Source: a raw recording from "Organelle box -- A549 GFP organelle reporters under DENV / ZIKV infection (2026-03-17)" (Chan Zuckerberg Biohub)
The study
Live A549 human lung adenocarcinoma cells, each well carrying one GFP-tagged organelle marker, were imaged in 3D every 6 h on a spinning-disk confocal in dengue-infected, Zika-infected and two uninfected control wells.

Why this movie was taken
It is one of many fields in a systematic collection on organelles during infection, not chosen for what it shows; it may be uneventful. This is the dengue condition. Left: GFP-tagged G3BP1, a stress granule marker, as a maximum projection that may not span the whole cell depth (gamma 0.7, fixed contrast, brightest parts can saturate). Right: label-free phase reconstructed from brightfield, one plane of the same field. No channel reports which cells are infected. Scale 0.353 µm per pixel. Five frames, at 0, 6, 12, 18 and 24 h after the first; filming began a few hours after virus was added, exact delay and dose not given. Cells can move, divide or detach unseen between frames. No bleaching, drift or focus correction was added. Fields of one well may overlap and are not independent replicates. Other fields cover Zika (D5) and uninfected controls (A5, B5).

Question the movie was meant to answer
Does the distribution or brightness of G3BP1, or the cells' appearance in phase, change over 24 h in the dengue-infected well, and in which cells?

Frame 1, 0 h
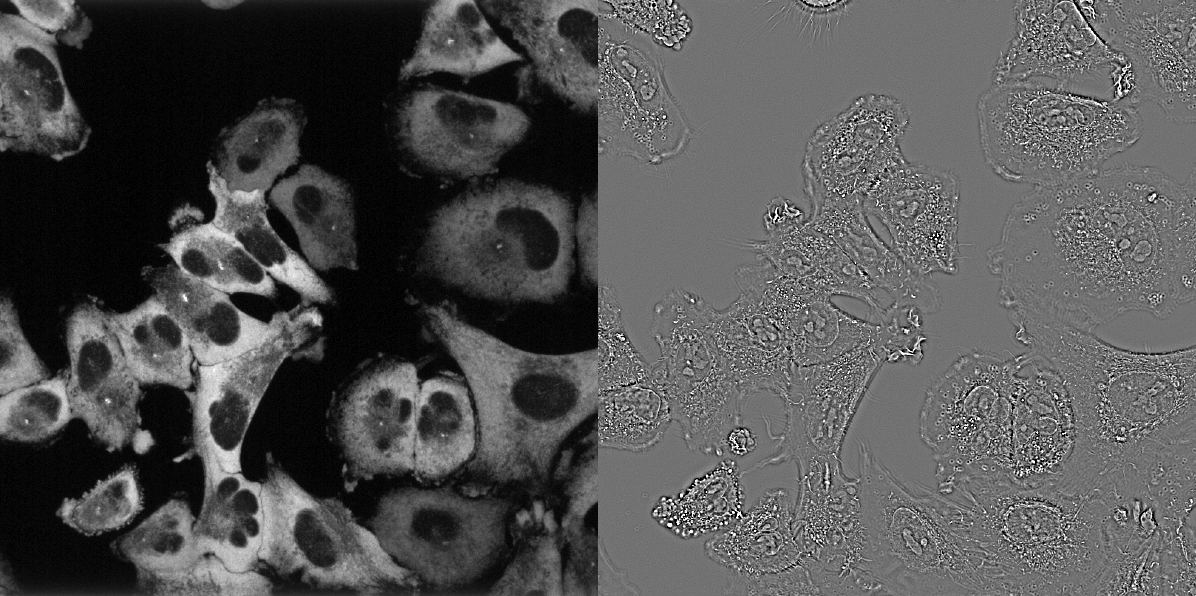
These A549 lung epithelial cells carry GFP-tagged G3BP1, an RNA-binding protein that normally stays dispersed in the cytoplasm. When translation initiation stalls, for example after PKR senses double-stranded viral RNA and phosphorylates eIF2α, released mRNA drives G3BP1 to condense into stress granules. Dengue copies its RNA on remodelled ER membranes, and in other work it often blunts this response, partly by engaging G3BP proteins. So infection could yield granules, redistribution or little change, and nothing here marks which cells are infected.

At this first time point the cells look largely unstressed. G3BP1 fills the cytoplasm and is excluded from nuclei, several of which are lobed or multiple. Many cells hold just one or two compact G3BP1-bright spots beside the nucleus, often inside a dimmer, mottled zone where organelles probably crowd out cytosol. That single central position suggests a centrosome-associated pool or a local aggregate rather than the scattered granules of a typical stress response, though small granules cannot be excluded. Brightness varies between neighbours, probably from expression level and cell thickness. In phase, most cells are spread and attached, with granular cytoplasm and visible nucleoli; a few small, rough, refractile bodies may be dying cells or remnants, with no cause assignable.

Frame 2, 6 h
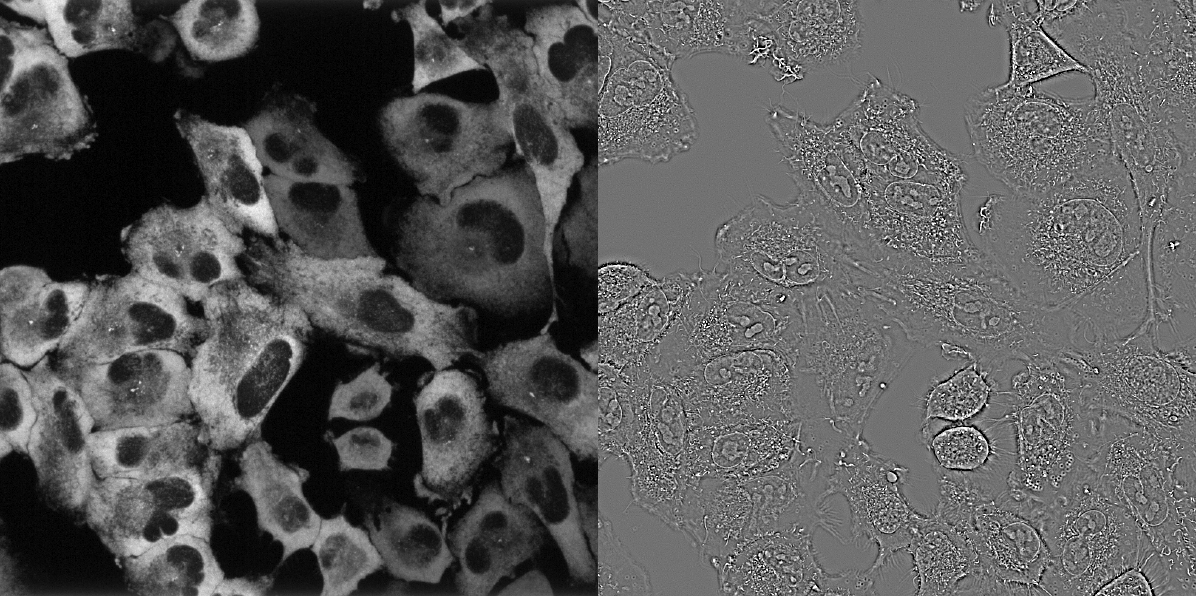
The cells mainly rearranged and increased in number over these 6 h, with no obvious stress granule response. The loose chain has become a more closely packed sheet, and cells now cover about 70% of the field instead of under 60%. Roughly a third more cells are in view, from division, entry from outside, or both. Uninfected wells of the study fill in similarly, so this is probably ordinary growth and migration rather than an effect of dengue. One cell near the large dim cell now stretches out a long, thin tail, consistent with migration and spreading. Such movement makes most individual cells hard to follow across the gap. Two small, compact cells now lie side by side, probably daughters of a recent division, although no mitosis was caught and rounding under stress could look similar.

G3BP1 remains mostly diffuse and cytoplasmic. Its bright spots still sit beside the nucleus in the dimmer zone, but in several cells they form loose clusters of a few puncta, and one cell has finer grains near its elongated nucleus. This extends the earlier picture of one or two compact spots. The central location still favours a centrosome- or organelle-associated pool over dispersed stress granules, but early, small condensates remain possible. None of this identifies infected cells.

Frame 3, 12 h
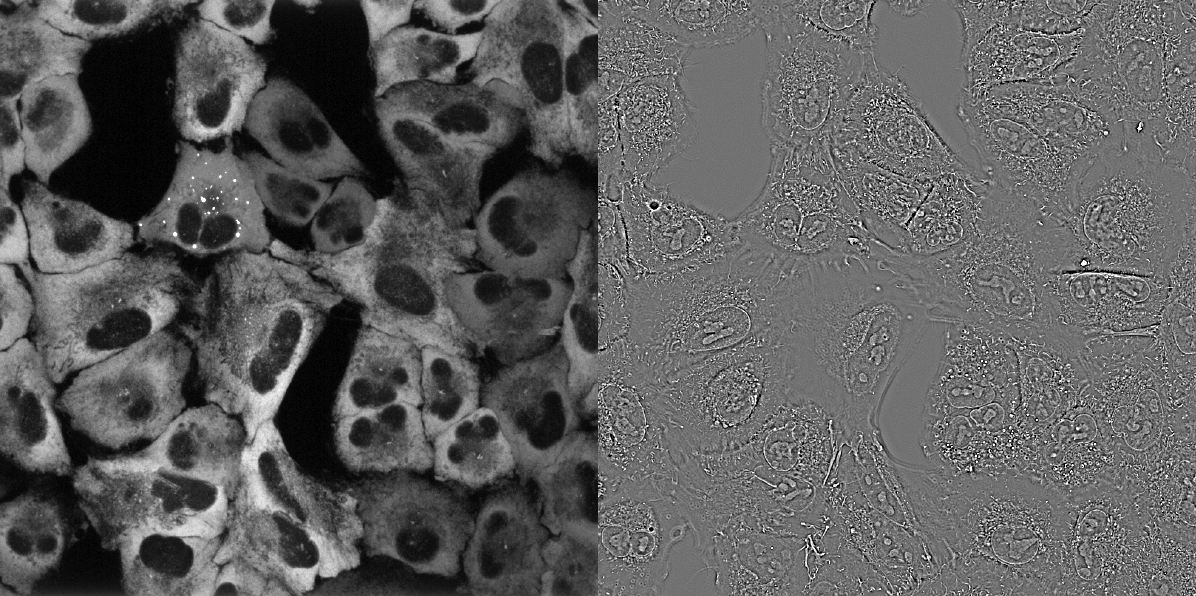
One cell has now assembled what look like true stress granules while its neighbours have not. In this binucleate cell, G3BP1 has condensed into about two dozen or more round, very bright foci scattered through the cytoplasm and around both nuclei, unlike the small juxtanuclear clusters seen before. It may be the two-nucleus cell that held only a central cluster at 6 h, but migration makes that match uncertain. Diffuse G3BP1 remains, so only part of the pool has condensed. In phase the cell is still spread and attached, with visible nucleoli, so it is not obviously dying.

Probably translation initiation stalled in this cell alone, as PKR sensing of viral RNA could cause. Oxidative or other stress would look the same, and in one uninfected control field of the same study a lone cell also holds many bright G3BP1 foci at this time. A single such cell is therefore no sign of infection.

Elsewhere G3BP1 stays diffuse. The cell with the elongated nucleus keeps its fine grains without clearly enlarging them, so whether they are early condensates remains open. The sheet has meanwhile filled in further.

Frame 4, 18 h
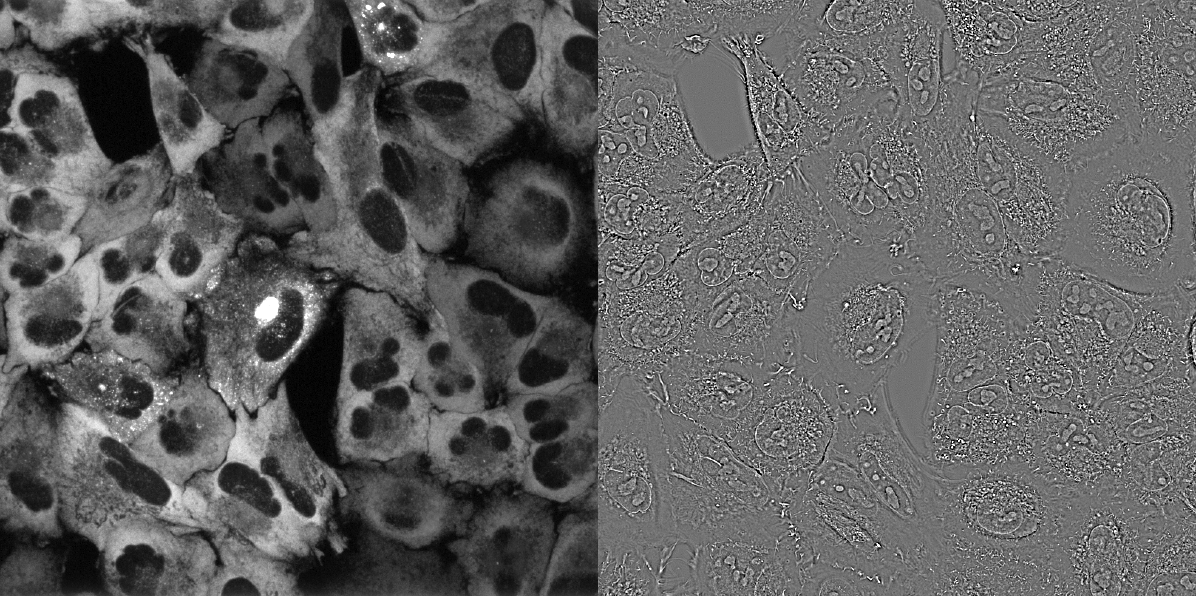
G3BP1 has now collected into one large mass in a single cell, and two others hold abnormal grains or foci. The cell with the elongated nucleus, probably the one with fine grains since 6 h, carries an intense body about 10 µm long and 7 µm wide in the hollow of its nucleus. Its cytoplasm has become coarsely granular and its diffuse G3BP1 has dimmed by about a fifth since 12 h, as if the pool is being drawn in. The earlier fine grains may therefore have been precursors of this condensation.

A solitary juxtanuclear mass this large suggests coalesced condensates, a microtubule-gathered, aggresome-like inclusion, or G3BP1 held near viral replication membranes, rather than ordinary stress granules. Infection, overexpression or other proteotoxic stress could each cause it. No cell in the three uninfected control fields compared holds such a mass at this time, so expression of the tag alone does not readily produce it. In phase the cell remains spread, with its granular material drawn in around the nucleus.

One cell at the sheet's upper edge has many bright foci, and another near the mass-bearing cell has scattered grains. These are weaker evidence, because a lone cell in an uninfected field also shows many foci at 18 h. The binucleate granule cell cannot be traced, so its granules may have dissolved or travelled with it. Most neighbours stay diffuse.

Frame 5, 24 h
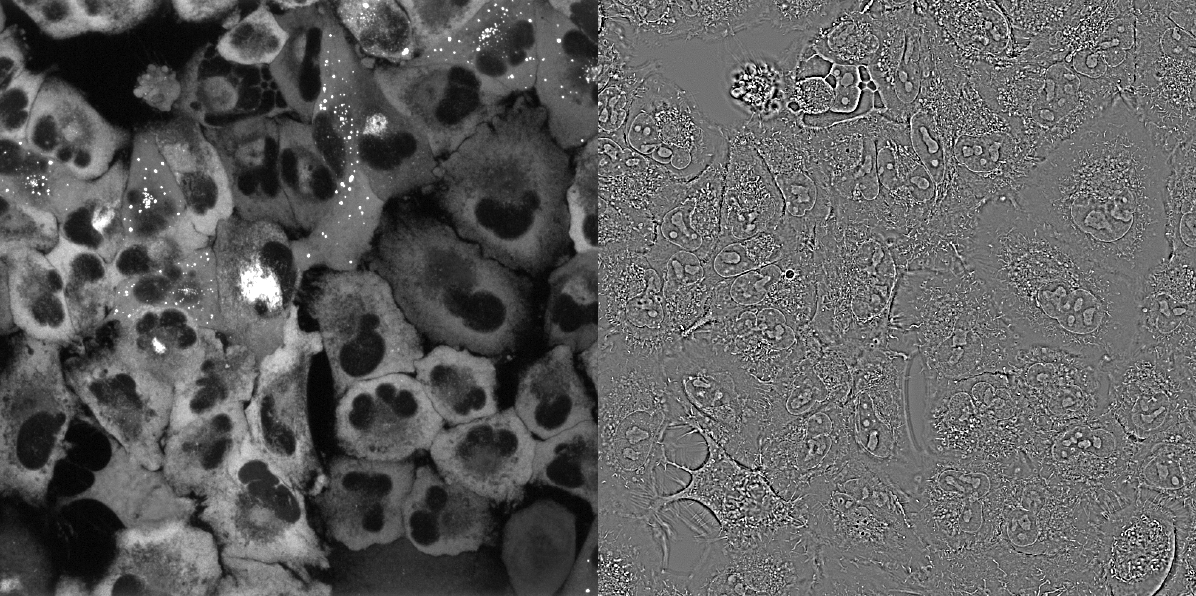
Condensation of G3BP1, confined to three cells at 18 h, now appears in roughly ten cells, in two forms. Six cells across the upper half and left of the sheet hold from about a dozen to about fifty round, separate foci in otherwise smooth cytoplasm, typical of stress granules. Translation initiation has probably stalled in each. Delayed sensing of viral RNA would fit such late, patchy onset. Crowding alone is unlikely, since uninfected control fields packed as densely show no such cells at 24 h, though local stress remains possible. The upper-edge cell, probably the one that had foci at 18 h, still carries coarse ones, so its condensates did not clear within the gap or had re-formed.

The mass-bearing cell, probably the same one, has enlarged its inclusion to about 15 µm, now ragged and mottled. The surrounding cytoplasm has lost its coarse grains, and its diffuse G3BP1 has brightened back to about the 12 h level. Some grains may have joined the mass and others dissolved. Smaller juxtanuclear masses sit in three other cells, one of them ring-like around a dark centre, so this is no longer a one-cell oddity.

Near the upper gap lies a rounded, blebbed, probably dying body beside a cell crossed by large G3BP1-free spaces, either vacuoles or retraction gaps. At the lower left another cell, without foci, has pulled back from its neighbours and left scalloped gaps crossed by retraction fibres. Many cells remain diffuse. The contrast with the control fields favours infection, but without an infection marker dengue cannot be assigned as the cause in any one cell.

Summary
G3BP1 is an RNA-binding protein that stays dispersed until stalled translation releases mRNA, which drives it to condense into stress granules. PKR sensing double-stranded viral RNA is one trigger. In other work dengue blunts this response even while it represses host translation, and granules in dengue-infected liver cells were absent or few and sporadic (PMC5225315).

At 0 h G3BP1 was diffuse and cytoplasmic, with one or two small juxtanuclear spots in many cells, as in uninfected cells. By 6 h there were more cells in a closer sheet, with little G3BP1 change. At 12 h one spread, binucleate cell held about two dozen or more scattered, granule-like foci. At 18 h another cell carried a compact mass about 10 by 7 µm amid coarse grains, and two others held abnormal foci.

By 24 h six cells contained many separate granules, while a cell that is probably the same mass-bearing one held an inclusion of about 15 µm, with smaller masses in three others. One cell had become blebbed and was probably dying. Many neighbours stayed diffuse.

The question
G3BP1 distribution clearly changes, in a minority of cells: one at 12 h, three at 18 h and roughly ten at 24 h, mainly in the upper half and left of the sheet. Brightness rises locally in granules and masses. Typical cytoplasmic brightness across the field barely changes, and neighbours differ from the start.

Three uninfected fields from two control wells help to interpret this. Two of them, from one well, each show a single cell with many foci, at 12 or 18 h, so a lone granule cell is not specific to infection. None shows several granule cells or any large mass at 24 h, although they fill in just as densely. A second dengue field shows both forms at 18 and 24 h, and a Zika field shows granules in many cells from 12 h. The late response is therefore probably linked to infection, but with few wells and no infection marker, no single cell can be called infected.

Phase mainly shows the sheet filling in, as in controls. Most granule-bearing cells remain spread and attached. The blebbed body, the adjacent vacuolated or retracting cell and another retracting cell appear at 24 h, with no cause assignable. Six-hour gaps prevent secure tracking.

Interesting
1. G3BP1 condenses in two forms, scattered granules and a large juxtanuclear mass (18 and 24 h). They could be separate responses: stalled translation versus an aggresome-like inclusion or G3BP1 gathered near viral replication sites, where it has been found in Zika-infected cells (PMC6613768). Masses recur in the second dengue field and are absent from the control fields, but the identities are uncertain. Stain for eIF3, poly(A) RNA, vimentin, p62 and dsRNA, and test whether cycloheximide dissolves each.

2. Granule-bearing cells are grouped at 24 h. Local viral spread, shared lineage or local stress could explain this. Confidence is low from one field. Stain for dengue NS3 or E protein afterward, and compare clustering across independent infected and control wells.

3. The 12 h granule cell is not recognisable at 18 h. Its granules may have dissolved, as in the sporadic assembly–disassembly cycles reported for dengue-infected liver cells (PMC5225315), or the cell may have moved away. The upper-edge cell, probably the same at 18 and 24 h, has foci at both times. Confidence is very low. Imaging every 10 minutes with a nuclear tracking marker and an infection reporter would distinguish these.

